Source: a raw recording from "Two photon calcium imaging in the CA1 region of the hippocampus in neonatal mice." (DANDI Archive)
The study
The authors image hippocampal area CA1 by two-photon microscopy in unanaesthetised, head-fixed mouse pups 5 to 12 days old, usually recording spontaneous movements at the same time. They ask how pyramidal cell and inhibitory interneuron activity relates to the pup's own movements, and whether this changes with age.

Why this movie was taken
It is one of many recordings in that collection, not chosen for what it shows, and may be uneventful. It shows the pyramidal cell layer of a postnatal day 8 GAD-Cre pup during spontaneous activity; no stimulus is stated. The single grey panel is GCaMP6s, virally expressed in pyramidal cells and interneurons; brightening reports calcium rises. The tdTomato channel identifying interneurons is not shown, so the cell types cannot be told apart by label. Each of the 168 frames averages 3 raw frames (about 0.36 s); the clip is a 59.36 s excerpt of a longer recording. Pixels are nominally 1 µm. Complex movements were recorded at 8.4-13.8, 18.9-22.8, 31.3-36.7 and 47.0-48.3 s; twitches at 7.8 and 58.3 s. The authors corrected motion, but movements can still shift the focal plane. Contrast is fixed; the picture may be rotated or mirrored.

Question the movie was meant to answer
Does fluorescence in CA1 cells change over the minute, where, and does any change relate in time to the pup's movements?

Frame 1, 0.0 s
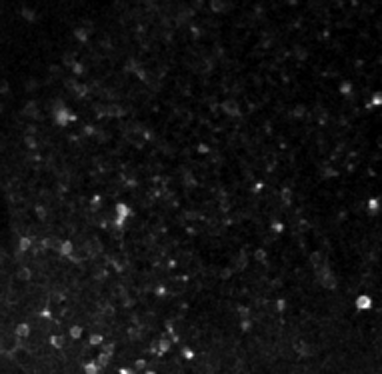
This is CA1 of an eight-day-old mouse pup, where pyramidal neurons pack their cell bodies into a layer among sparser GABAergic interneurons. When a neuron fires, calcium enters through voltage-gated channels and binds GCaMP6s. The sensor brightens quickly and fades over a second or more, so a short burst should span several of these 0.36 s frames. In other work on neonatal rats, twitches and startles trigger early sharp waves in the hippocampus, probably through sensory feedback relayed by the entorhinal cortex, although such bursts also arise without movement (PMC10217913). Around this age, perisomatic inhibition is also maturing, and it probably begins to restrain them. The recording asks whether these cells' calcium follows the pup's spontaneous movements.

No movement is recorded until 7.8 s, and the population looks mostly quiet: most somata barely rise above the surrounding neuropil. Several cells in the denser cluster appear as rings, because the sensor fills the cytoplasm but is largely kept out of the nucleus. One small bright cell there extends thin processes, and an isolated soma is also a bright ring. These could be active, but strong expression or high resting calcium would look the same in one frame. Their shape cannot identify them as interneurons. A single frame is only a provisional baseline, since some cells may still hold calcium from firing before the clip began.

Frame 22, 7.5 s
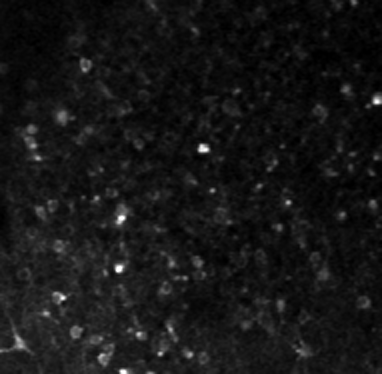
CA1 cells first fire sparsely and one after another, then begin a shared rise before any movement is recorded. A ringed soma in the denser region brightens at 2.5 s, dims by 3.6 s and has faded by 5.0 s, when a nearby cell takes its turn. Such staggered rises and fades suggest brief bursts in individual cells, each followed by calcium clearance, and argue against one focal shift. The isolated bright soma and the small cell with processes from the first frame have dimmed, so both were probably active then.

A multipolar cell, dark at 3.6 s, lights up in soma and several dendrites at 5.0 s, then fades. Spikes back-propagating into the dendrites could produce this. Its shape is interneuron-like but proves nothing.

From 6.0 to 7.5 s activity broadens: of about 440 candidate cell sites, the share standing above baseline grows from roughly 5% to 17%, the neuropil brightens with them, and a second cell with long processes lights up. Outlines hold their place, so more firing is likelier than refocusing. The twitch comes at 7.8 s, at the very end of this frame's averaging window, so sensory feedback is an unlikely cause; ongoing network activity or shared drive is possible.

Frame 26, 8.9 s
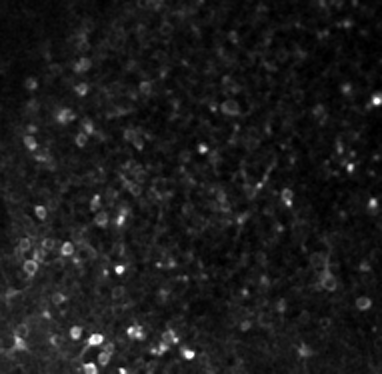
CA1 carries the rise that began before the twitch (7.8 s) into its widest activity so far as the complex movement starts (8.4 s). Between 7.5 and 8.2 s the share of active sites grows from about 17% to 31%, and the neuropil brightens with them. In the denser region, a ringed soma brightens at 8.2 s and stays bright. Two somata near the multipolar cell climb over successive frames, one of them from dim at 7.8 s to strong at 8.5 s. This build-up fits spikes adding calcium faster than it is cleared. The steepest recruitment falls around the twitch, so sensory feedback may have amplified it, but a rise already under way points to motor-related or ongoing network drive as well.

By 8.9 s a group of thin-rimmed somata and a dendrite-like process also stand out. These are less certain: the tissue smears at 8.5 s, and elsewhere somata disappear as others appear, so part of that later change is probably a new focal plane. The multipolar cell fades too, through calcium clearance or loss of focus. The main rise came before the smear, so it is not a focal effect. About three in ten sites active together within a second or so is a partial population burst, not a volley of every cell.

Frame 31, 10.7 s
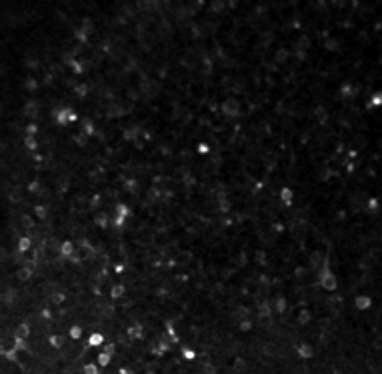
CA1 holds its broad activity until about 9.6 s and then lets it go, although the complex movement continues: the share of active sites halves, from about 30% at 9.2 s to 15% at 10.7 s. In the denser region, one ringed soma brightens abruptly at 9.2 s, then slowly fades through 10.7 s. Its ringed neighbour was already bright at 8.9 s and dims as the first cell peaks. A third soma nearby rises only at 9.6 to 10.0 s. Fast rises, slower decays and staggered onsets fit brief bursts followed by calcium extrusion and buffering, so cells share the same second or two of heightened activity without firing as one sharp volley.

From about 9.6 s many somata and the neuropil dim together while outlines keep their place. Fewer active axons and dendrites could explain this, perhaps with inhibition helping to end the firing; a shift of focus is a weaker explanation. A multipolar cell at the edge of the denser region shows its branches more clearly from 10.0 s without its soma clearly brightening, which suggests tissue displacement more than new spiking. Movement alone is evidently not sustaining activity across the population.

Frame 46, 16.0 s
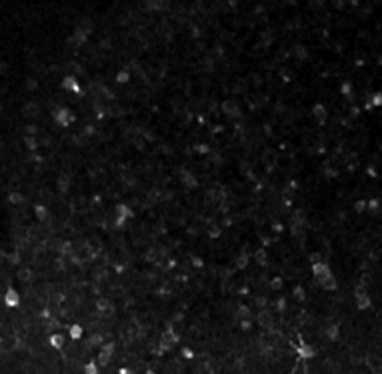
CA1 drains its movement-period calcium while the pup is still moving, then recruits a different, sparse set of cells after the movement ends at 13.8 s. The brightest soma in the denser region fades progressively from 10.7 to 13.5 s. The isolated central soma holds until about 12.4 s, then dims. This staggered decay fits individual bursts ending, with calcium being pumped out and unbinding from GCaMP6s. A small cell and its two processes brighten at 11.4 s, so firing has not stopped entirely.

By 14.9 s a pear-shaped soma, inconspicuous at 14.2 s, is bright and stays so at 16.0 s. A multipolar cell lights up in its dendrites over the same step, then partly fades, probably reflecting dendritic calcium entry during a burst. Other cells, including a ringed soma in the denser region, brighten only by 16.0 s. Tissue settling could reveal some of them, but staggered onsets among steadier neighbours favour real activity. Delayed feedback, release from inhibition or ongoing network drive are all possible.

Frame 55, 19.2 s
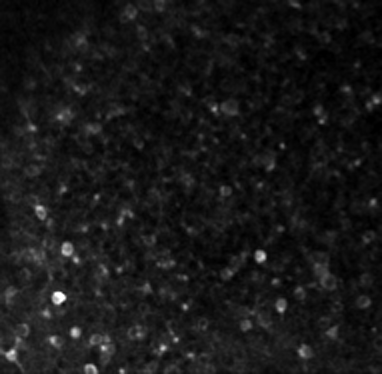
CA1 first falls back to sparse firing, and then a shared rise begins just before the second complex movement (18.9 s). The pear-shaped soma and the multipolar cell from the last note fade by 17.8 s as calcium clears, leaving about 4% of sites active. An elongated cell, faint at 16.4 s, lights up in soma and long processes by 17.1 s, then slowly dims. A distant ringed soma brightens abruptly at 18.1 s. A triangular cell in the denser region rises at 18.1 s and is intense by 18.5 s, dendrites included, as expected if spikes or strong synaptic drive open dendritic calcium channels. By 18.5 s about 11% of sites and the neuropil have risen too. Because outlines hold steady, these are convincing bursts. Feedback from the coming movement cannot cause them; motor-related input or ongoing network activity could.

By 19.2 s, just after onset, about a fifth of sites are active. Recruitment probably contributes, but the triangular cell loses its dendrites while its soma stays bright, and the pear-shaped soma vanishes, so a focal shift is also likely.

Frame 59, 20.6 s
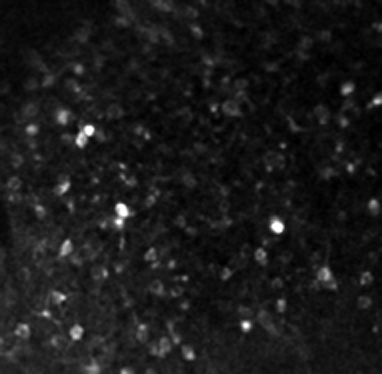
CA1 reaches broad, scattered recruitment in the second complex movement, with about a quarter of sites active from 19.5 to 20.6 s while individual members change. Two touching somata at the far side of the denser region light up in turn: a compact one by 19.5 s and its ringed neighbour by 19.9 s, both still bright at 20.6 s. A nearby soma brightens from 19.5 s and keeps climbing, as expected if continued spiking adds calcium faster than pumps remove it. In the sparser region, one soma jumps at 19.5 s, stays strong through 20.3 s and then shrinks and dims, while another ignites only at 20.3 s.

The brightest soma at 19.2 s meanwhile fades, so many cells are raised together but their bursts are not locked to one instant. These individual onsets, half a second or more into the movement, could follow sensory feedback, but the population rise had already begun before onset, so motor-related or ongoing network drive must contribute. Tissue shift, with smearing at 19.9 s and altered cell outlines at 20.6 s, makes the fainter newcomers and the process beneath the climbing soma less certain.

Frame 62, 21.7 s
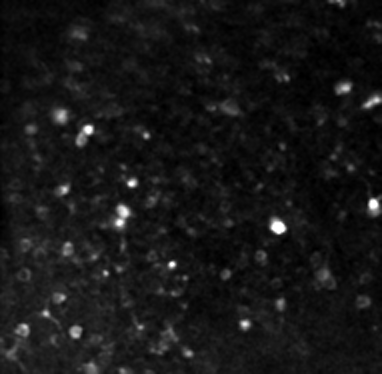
CA1 reaches a peak in overall calcium signal at 21.0 s and then starts to drain while the second movement continues, with a few cells still joining. Somata and neuropil peak together at 21.0 s and the share of active sites falls from about 25% to 14% by 21.7 s. The tissue is displaced and smeared at 21.0 to 21.3 s, and several somata lose their rings and recover by 21.7 s, so the exact height of the peak is uncertain; the fall as outlines recover probably includes real calcium clearance.

In the denser region, a soma that was barely visible at 20.6 s lights up by 21.0 s and stays bright, outlasting the excursion, which favours a real burst. At the edge of the sparser region, another brightens sharply at 21.7 s, against the general decline. The ringed member of the touching pair dims while its compact partner stays bright, as if its burst has ended. The brightest soma in the sparser region stays intense, so its spiking has probably persisted or its sensor has yet to recover. With onsets spread over two to three seconds, a single volley of sensory feedback is unlikely; repeated feedback or ongoing network drive fits better.

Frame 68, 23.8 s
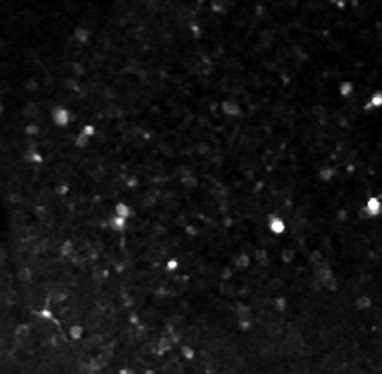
CA1 winds down as the second movement ends (22.8 s), but activity persists or begins in a few cells. In the denser region, several ringed somata and the surrounding neuropil dim through 23.8 s while neighbouring outlines hold their place. Calcium clearance after fewer spikes fits this better than tissue shift alone.

Against that decline, the small multipolar cell, moderately bright at 22.0 s, becomes intense in its soma and at least three processes by 22.7 s, then slowly fades. Return of focus after the smear at 22.4 s may help reveal its processes, but nearby somata do not brighten with it, so a burst carrying calcium into its dendrites is likely. Its timing suits delayed feedback or release from inhibition, though ongoing network drive could do the same.

A compact soma brightens at 22.0 s and stays bright, while the strongest somata in the sparser region barely fade, so spiking probably outlasts the movement there. The process below the climbing pair also remains visible in the steadier frames, which makes it more convincing as a dendrite of the lower cell.

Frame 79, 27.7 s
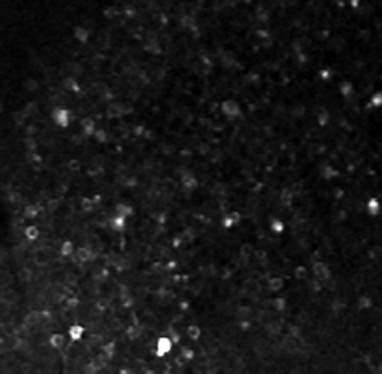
CA1 completes its post-movement decline by about 25.6 s, then rebuilds activity with the pup recorded as still: nearly 5 s after the second movement ended and 3.6 s before the next. The small multipolar cell loses its dendrites first, then most of its somatic signal, while the strongest somata slowly dim, consistent with calcium being pumped out after spiking stops or slows.

Recruitment then accelerates, from about 2% of sites at 25.6 s to 14% at 27.7 s, and the neuropil brightens steadily with it. In the sparser region, one soma flashes at 25.2 s and fades, and another, rising at 26.7 s, is strong by 27.0 s. In the denser region, a ringed soma brightens at 26.3 s. A soma that had dimmed until about 25 s begins to climb at 27.4 s and jumps at 27.7 s, when a larger one becomes intense beside a spot that lit at 26.7 s and several rings emerge.

Stable outlines make real bursts more likely than tissue shift, though focus could reveal fainter rings. Immediate sensory feedback is unlikely; spontaneous network drive, perhaps through shared excitatory input, fits better, so movement is not required for clustered activity.

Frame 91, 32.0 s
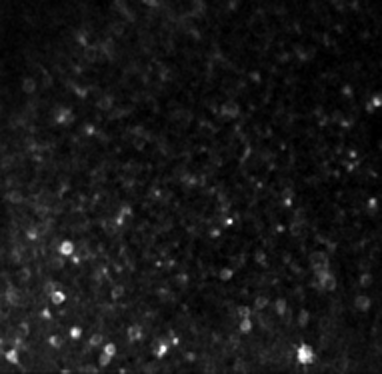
CA1 builds a broad rise while the pup is still: the share of active sites reaches about 22% by 28.8 s and, after a brief dip, 26% at 30.9 s, close to the level at the start of the first movement. Small local groups make it up. In the denser region, a ringed soma gains a bright, touching partner at 28.4 s; both fade by 29.9 s as calcium clears, and the original cell brightens again by 31.3 s. Nearby, two somata light up at 29.9 s and a third joins between them by 30.6 s. Outlines hold, so this is real, staggered recruitment. Shared input is likely; gap-junction coupling is possible but untested here.

At 30.9 s, just before the third movement is recorded (31.3 s), the radiating dendrites of the multipolar cell that lit at 5.0 and 14.9 s begin to brighten, and they strengthen at 31.3 s amid steady surroundings, suggesting spikes or synaptic drive opening dendritic calcium channels. Feedback from that movement cannot start this; motor-related input or ongoing activity could. By 32.0 s its soma is intense while the branches shorten, but many cells change outline or vanish together, so a focal shift confounds that step and the apparent fall across the population as movement begins.

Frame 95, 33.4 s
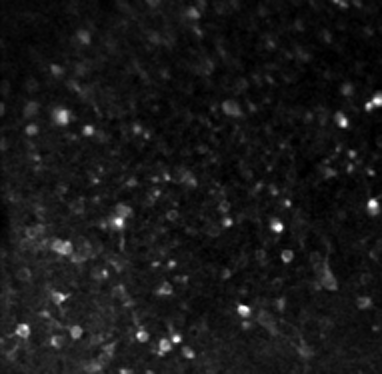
CA1 is being carried through the focal plane as the third movement continues, so apparent activity has to be read cautiously. In the sparser region, one cell first appears as a compact spot at 32.3 s and opens into a ring by 33.1 s, as expected if the optical section passes from its edge into its nucleus. In the denser region, a ringed soma turns angular and shows short processes, while a triangular cell gains a dendrite-like extension. The intense multipolar soma is nearly gone by 33.4 s; this is faster than GCaMP6s would usually release calcium, so loss of focus probably contributes.

Some firing probably continues. One soma brightens progressively from a dim ring at 32.0 s, and a second, in the sparser region, is strong by 33.1 s and stays so at 33.4 s. A central soma jumps at 33.4 s as the process beneath it reappears. It is the lower cell of the earlier climbing pair, which had kept that process and a strong signal until the movement began, so it has mainly returned to focus; it comes back brighter than it left, which leaves room for new calcium. These changes, without general neuropil brightening, give no sign of a synchronous volley about two seconds into the movement.

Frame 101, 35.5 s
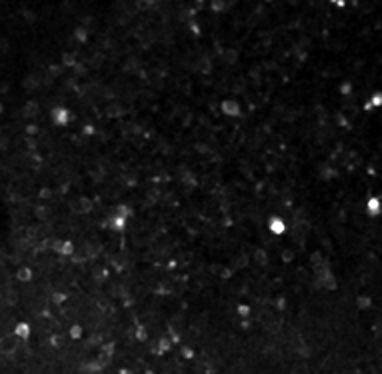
CA1 lets most of its movement-period calcium decay while the pup is still moving, as it did during the first movement: the share of active sites falls from about 18% at 33.4 s to 8% at 35.5 s. In the denser region, the triangular cell dims progressively, one member of a touching pair fades by 34.5 s and its ringed partner follows. Several bright somata near the region's edge also fall stepwise, and the neuropil darkens. Gradual, staggered loss fits spiking that stops or slows while pumps remove calcium; stronger inhibition could contribute. Smearing around 33.8 to 34.1 s means focus may explain some losses, including dendrite-like processes.

A few cells run against this trend. In the sparser region, one soma climbs from 33.4 s to become intense by 34.5 s and stays so, as expected from continued spiking. A dim ringed soma in the denser region brightens slowly from 34.8 s, while another ring emerges at 34.5 s and then fades. The central soma keeps its brightness and process now that the tissue is back near its pre-movement plane, so continued firing or slowly cleared calcium is likelier than a lasting change of focus.

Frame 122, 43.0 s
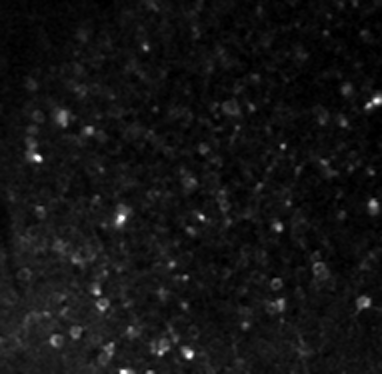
CA1 lets the third movement's calcium drain after it ends (36.7 s), yet keeps recruiting scattered cells while the pup is recorded as still. The intense soma in the sparser region shrinks and dims stepwise through 43.0 s. This is slow for one short burst, so tapering spiking or a heavy calcium load is likely.

At 37.3 s, 0.6 s after the movement, a ring in the denser region and a soma beside the isolated bright cell light up; a second soma there and two more rings follow by 38.0 s, and most are fading by 40.5 s. Delayed feedback, release from inhibition or shared network drive could cause this. Different cells follow: by 39.1 s, rings in the denser region and a soma with a long dendrite-like process; by 40.5 s, a ring near it; by 41.9 s, a compact cell. About 14% of sites are active at 40.5 s and only 4% at 42.7 s. From 42.3 s the isolated soma from the first frame brightens again, and by 43.0 s it shows a process, four seconds before the next movement.

Outlines mostly hold, favouring real, staggered bursts. The central soma fades only slowly and brightens again at 39.5 s, so repeated firing fits better than one burst.

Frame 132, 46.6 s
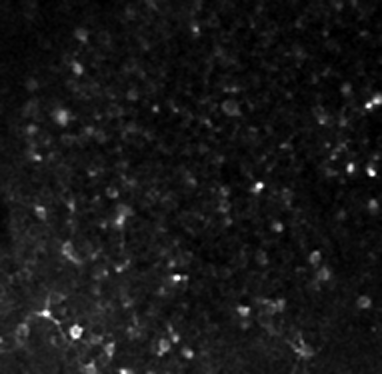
CA1 keeps passing activity between small groups of cells while the pup is still, ending in a cluster of bursts just before the fourth movement (47.0 s). The share of active sites stays near 13 to 17%, so membership changes more than the total. In the denser region, one soma jumps at 43.4 s and is fading by 44.8 s, while nearby rings appear and fade with it. A compact soma in the sparser region ignites at 44.1 s and stays bright to 45.9 s. From 44.4 s the multipolar cell with radiating dendrites lights up again, peaks in soma and branches at 44.8 s, then slowly fades, as expected if dendritic calcium channels open during a burst and pumps then clear the load. Two more sparse-region somata fire at 45.1 s and stay bright.

Between 45.9 and 46.6 s, a different multipolar cell brightens with its long branches, a ringed soma beside it becomes intense, and several distant compact somata light up. Steady outlines favour real firing. Feedback from the coming movement cannot explain this; motor-related input or ongoing network drive could, and similar clustering earlier in stillness means the timing may be coincidence.

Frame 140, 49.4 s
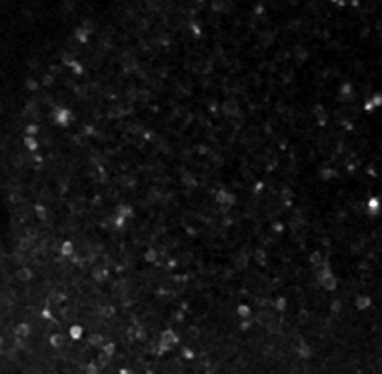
CA1 shows a brief rise during the short fourth movement, then begins clearing that calcium within about a second of the movement's end (48.3 s). The share of active sites doubles from about 14% at 47.3 s to 27% at 48.0 s, similar to the earlier movement-period rises but shorter, and is down to 8% by 49.4 s. In the denser region, a ringed soma that is dim at 47.6 s is bright by 48.0 s, when a triangular soma also lights up and many other rings stand out. A sparse-region soma is already intense at 47.6 s and stays so, suggesting continued spiking or a heavy calcium load.

The movement also changes the plane: the multipolar cell loses its long branches and other outlines change by 47.6 s. From 48.0 s, however, outlines mostly hold while somata and neuropil dim together through 49.4 s. That shared decay suggests calcium really was raised, rather than cells merely entering focus. The soma beside the multipolar cell was saturating before onset and fades only afterwards, so ongoing activity contributes. Later recruitment fits sensory feedback, though motor-related or network drive remains possible.

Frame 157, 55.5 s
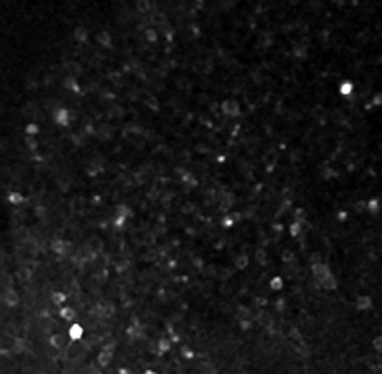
CA1 clears the fourth movement's calcium and then restarts twice while the pup is recorded as still. Somata and neuropil keep dimming to 50.5 s, when only about 3% of sites are active. A first modest rise follows, more than 2 s after the movement: a compact cell in the denser region is bright by 51.2 s, and a triangular soma there and one of a touching pair in the sparser region by 51.5 s. It takes in the neuropil and about 13% of sites by 52.3 s and has drained by 53.7 s, as expected if a short spell of shared firing ends and pumps clear its calcium. A ringed soma with a short process at the tissue's edge is intense by 52.6 s and then fades stepwise. In the touching pair, the first cell fades before its partner jumps to near saturation at 54.0 s and stays there, so the two do not simply fire together.

The intense soma beside the multipolar cell, probably the one saturated before the fourth movement, dims steadily to 54.4 s, then saturates again at 55.1 s as two nearby rings brighten, and by 55.5 s about 15% of sites are active. Outlines largely hold, favouring renewed spiking over a focal shift. Spontaneous network drive fits best: the last movement ended 7 s earlier, and the next twitch is almost 3 s away.

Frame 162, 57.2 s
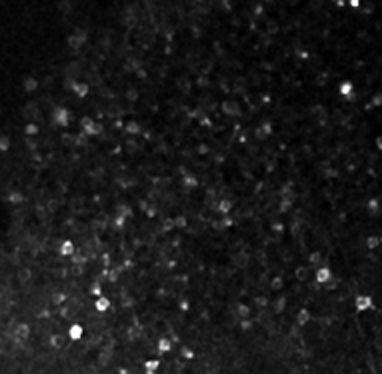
CA1 builds its broadest rise yet recorded in stillness: the share of active sites grows from about 15% at 55.5 s to 28% at 56.2 s, matching the movement-period rises, and stays near a quarter through 57.2 s. This is 8 to 9 s after the last movement and begins more than 2 s before the next twitch (58.3 s). The neuropil brightens with the somata. A small group of rings emerges from 55.8 to 56.2 s, a separate cluster brightens from 56.5 s, and a soma above the saturated cell ignites at 56.9 s.

At 57.2 s, at least four separated sites rise within one frame: a ringed soma with a small touching partner near the saturated cell, a compact cell, a ringed soma in a previously diffuse patch, and a dim ring that becomes an intense soma with a process. Several other cells fade and steadier outlines hold their place, so bursts are likelier than refocusing. Sensory feedback from the coming twitch is ruled out; shared network drive probably recruits these cells, though motor-related input remains possible. The saturated soma does not visibly decline, suggesting continued spiking or a heavy calcium load.

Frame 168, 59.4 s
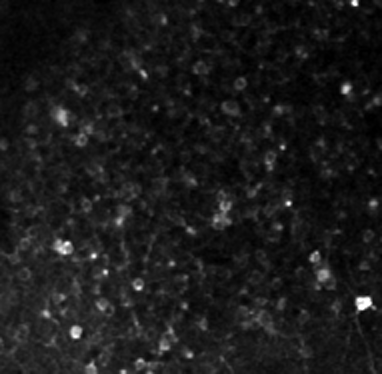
CA1 ends the minute with its widest activity, recruiting many more cells in the second after the twitch (58.3 s) on top of a rise already under way. The share of active sites eases to about 23% at 58.3 s, then grows to 35% by 59.4 s, and the neuropil brightens too; the recording stops before the peak is clear. This is a partial population burst, slightly broader than the one around the first twitch and movement. In the denser region, a compact cell ignites at 57.6 s, too early for twitch feedback. The saturated soma finally dims, and the ringed soma near it fades stepwise through 59.4 s as calcium is cleared, so older bursts end while new ones begin.

A touching partner beside another ringed soma lights up at 58.3 s, too close to the twitch to assign a cause. Later rises suit sensory feedback better: a small cell with short processes at 58.6 s, resaturation of the soma with a long process at 59.0 s, then a ringed soma and a separate cluster by 59.4 s. Ongoing network drive could produce the same sequence, and new thin processes and altered outlines after 58.6 s suggest a focal shift contributes.

Over the minute, shared rises occur during both movement and stillness, so movement may bias recruitment but is not required.

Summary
CA1 pyramidal cells and interneurons fire bursts that let calcium in through voltage-gated channels; GCaMP6s reports the load until pumps and buffers clear it. Over this minute small, changing groups of cells added up to repeated shared rises in somata and neuropil, each recruiting at most about a third of 440 candidate cell sites. Activity began to broaden before the first twitch, reached about 31% of sites at 8.2 s and largely drained before the first movement ended. A second rise began at about 18.5 s, just before movement, and peaked at 19.5 to 21.0 s. A third grew during stillness (22% at 28.8 s, 26% at 30.9 s) and fell through the third movement (31.3-36.7 s), whose focal shifts confuse 32-33 s. A brief rise came with the fourth movement (27% at 48.0 s), a modest one in stillness at 52.3 s, and a broad one from 56.2 s (28%), which grew to 35% by 59.4 s after the last twitch. Shared excitatory drive probably groups the cells, and maturing inhibition may limit their spread, but neither was measured.

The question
Partly answered. Fluorescence clearly changes throughout the field, in somata, some dendrites and neuropil: the isolated soma is bright at 0.0 s, dim by 6 s, moderately bright at 43.7 s and intense with a long process at 59.4 s. The relation to movement is loose. Signal rises most around the first twitch and movement and the second movement, less with the fourth and not with the third, where it was already high. The first two rises started before the recorded movement, and rises of similar size occur in stillness (28-31 s, 56-57 s). Averaged over movement periods the signal is higher than in stillness, but no more than shifted movement times often give (p about 0.1 to 0.2); rises within 2 s of onset exceed chance (p about 0.01 to 0.03), driven by two of only four movements. In another minute from this pup, with only twitches and a startle, the same count reached about 60% of sites, so much fuller bursts are possible here. In other work, motor cortex of rats this age responds to twitches but not to waking movements (PMC6320070); whether that gating reaches CA1 is not tested here. Cell types remain unknown.

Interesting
1. One ringed soma beside the small multipolar cell brightens repeatedly (8.9, 14.6, 27.7, 46.6, 55.1 s) and its dark centre fills in the later bursts. It may be unusually excitable; the filling could be nuclear calcium, saturation or nuclear sensor leakage. Recurrence is fairly certain, its cause is not. Targeted patch recording and a nucleus-excluded sensor would test this.

2. One multipolar cell lights up in soma and dendrites four times (5.0, 14.9, 30.9, 44.4 s), each starting outside recorded movement. Back-propagating spikes or strong synaptic input could do this, and it may be an interneuron. Brightening is convincing, identity is not. The tdTomato channel would test identity; faster dendritic imaging with patch recording would test mechanism.

3. Shared rises form before movement (18.5 s), before twitches (7.5, 56.2 s) and in stillness far from either (52.3 s). In neonatal rats, early sharp waves can also occur without movement (PMC10217913). Spontaneous network drive or motor-related input could explain them. I am fairly confident that the rises are real, but not that they anticipate movement. Longer recordings with shuffled movement times, muscle recordings and entorhinal silencing would separate these.

